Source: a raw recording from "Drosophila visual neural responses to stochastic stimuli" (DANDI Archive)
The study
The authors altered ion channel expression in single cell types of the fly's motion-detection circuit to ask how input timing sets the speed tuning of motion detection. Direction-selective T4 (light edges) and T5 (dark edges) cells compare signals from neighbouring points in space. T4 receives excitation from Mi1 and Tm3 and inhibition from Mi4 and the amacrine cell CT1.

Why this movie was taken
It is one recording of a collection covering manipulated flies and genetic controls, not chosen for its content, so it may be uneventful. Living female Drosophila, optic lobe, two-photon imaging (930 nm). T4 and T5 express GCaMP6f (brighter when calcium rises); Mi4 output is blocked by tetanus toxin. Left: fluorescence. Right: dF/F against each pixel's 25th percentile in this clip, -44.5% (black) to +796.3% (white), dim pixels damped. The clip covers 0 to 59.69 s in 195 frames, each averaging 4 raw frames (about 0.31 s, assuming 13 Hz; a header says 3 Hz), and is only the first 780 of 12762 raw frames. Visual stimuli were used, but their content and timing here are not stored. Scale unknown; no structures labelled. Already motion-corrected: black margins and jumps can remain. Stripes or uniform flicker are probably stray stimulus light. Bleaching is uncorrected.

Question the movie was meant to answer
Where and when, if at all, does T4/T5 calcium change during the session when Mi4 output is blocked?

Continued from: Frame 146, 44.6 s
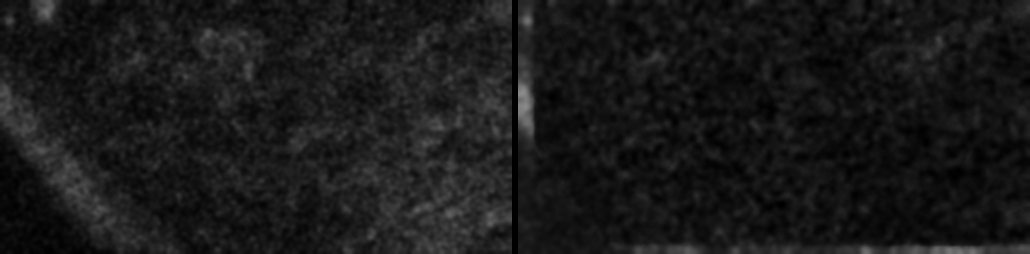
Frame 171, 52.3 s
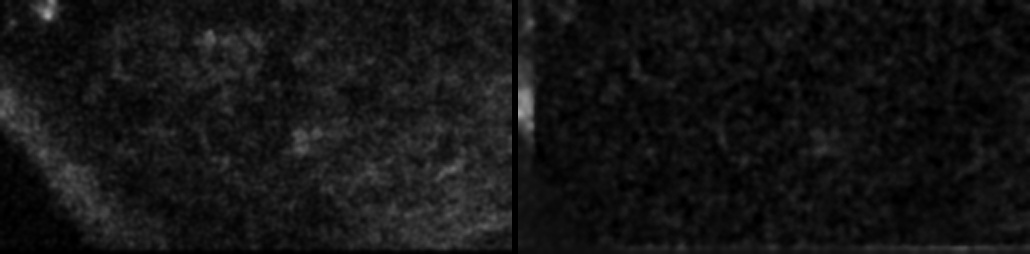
A weaker T4/T5 response crosses the field again, in the same direction as the pass at 33 to 36 s. After quiet through 45.8 s, a patch near the far margin brightens at 46.5 s. A forked process at the border of the broad labelled region follows, rising from near rest at 46.8 s to about five times that signal at 47.4 s. Profiles nearer the diagonal band light up at 48.0 s, and a compact beaded group beyond them peaks at 48.6 s and fades over about the next second.

The forked process was faintly visible beforehand, keeps its place throughout, and falls back to a weak remnant by 52.3 s, as calcium entry and clearance would. The order is the reverse of that at 23 to 26 s, so the edge has probably reversed too.

Stray light outside the tissue falls over this bout, which suggests a dark edge and mainly T5. The diagonal band rises only a little, as at 24 s, in keeping with a structure driven by light edges. Other recordings respond at the same time. Signal again recovers within seconds without Mi4 output.

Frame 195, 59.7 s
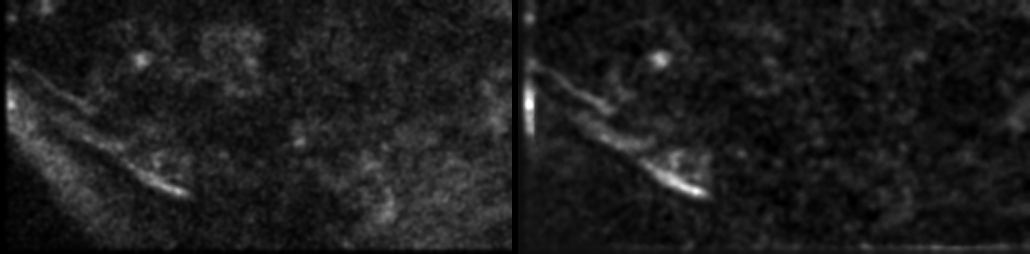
T4/T5 processes beside the diagonal band begin another response as the clip ends, repeating the start of the first one. Through 57.2 s only weak, brief brightening appears, including at the forked process's remnant. From about 57.5 s faint curved profiles are visible beside the band, while a thin process in the broad labelled region brightens for a moment. At 59.7 s long neurites running parallel to the band are far above baseline, the brightest ending next to a lacy tuft, perhaps its fine branches, and a separate rounded profile lights up deeper in.

The same neurites, the same tuft and the same rounded profile lit up together at 11.1 s, 48.6 s earlier. Chance focal movement would hardly restore so detailed a pattern, so the same cells are responding to the same step of a repeating stimulus. Stray light outside the tissue is rising too, as it did before.

The recording stops before the response can advance, so its direction and decay are not seen. The repeat shows that, with Mi4 output blocked, T4/T5 still respond reliably to whatever is shown.

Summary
T4 and T5 turn light changes at neighbouring points into direction signals, T4 for light edges and T5 for dark. In T4, Mi4 and CT1 inhibition offsets Mi1 and Tm3 excitation; here Mi4 output is blocked. GCaMP6f reports calcium from both cell types together.

After a brief shared rise at 0.3 s, most processes stayed near rest until about 11 s. Four orderly waves of calcium followed. At 11.1 to 14 s activity began in neurites beside the diagonal band, passed through neighbouring groups and reached the far margin in about three seconds. A weaker wave took the same direction at 23.4 to 26 s. At 33.5 to 36.6 s a strong wave ran the opposite way, and a weaker one followed that way at 46.5 to 49 s. At 59.7 s the first wave's opening pattern returned, in the same processes.

Cells behind each front dimmed within about a second. Landmarks shifted little, so focus changes redraw details but do not make the waves.

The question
T4/T5 calcium does change, locally and briefly, at the times above. Five other recordings from the dataset, including two driver controls, have bouts at nearly the same times, and two repeat the reversal of order most clearly. One of these seems to show the same field despite its different label, so it may not be an independent fly. The responses are therefore stimulus-driven, most likely by edges sweeping one way and then back. Light outside the tissue rises during the strong waves and falls during the weak ones, which suggests light edges (mainly T4) and dark edges (mainly T5). Opposite strong waves lit neighbouring, parallel strips rather than the same one, so direction preference apparently persists without Mi4 output. Between waves signal returned to rest, with no runaway activity. Without stimulus records or matched planes, Mi4's contribution to strength or speed tuning cannot be measured.

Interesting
1. Away from the band, about 60% of the strongly responsive area favoured one strong wave over its reverse by at least two to one. Terminals preferring opposite directions lie in separate lobula plate layers, which would explain the parallel strips. CT1 and C3 also inhibit the same side of the T4 dendrite (PMC6338461), and blocking Mi4 was reported to leave directional behaviour intact (PMC7069908), so the circuit may be redundant. Confidence is moderate, with one pass per direction and polarity. Test many repeats, in matched planes with controls, and block CT1 as well.

2. The diagonal band rose about three- to more than fourfold in the two light-edge waves, but less than twofold in the dark-edge ones. It may be T4 dendrites in medulla layer 10. Confidence is moderate for the light preference and low for the anatomy. Use a T4-only driver and known stimuli.

3. Long neurites beside the band lit up first at 11.1 s and again at 59.7 s, just as fine branches beside their tips did. Calcium may fill connecting neurites as well as arbors, perhaps through voltage-gated channels. The repeat is clear, the mechanism is a guess. Label single cells and image neurite and arbor together, faster.

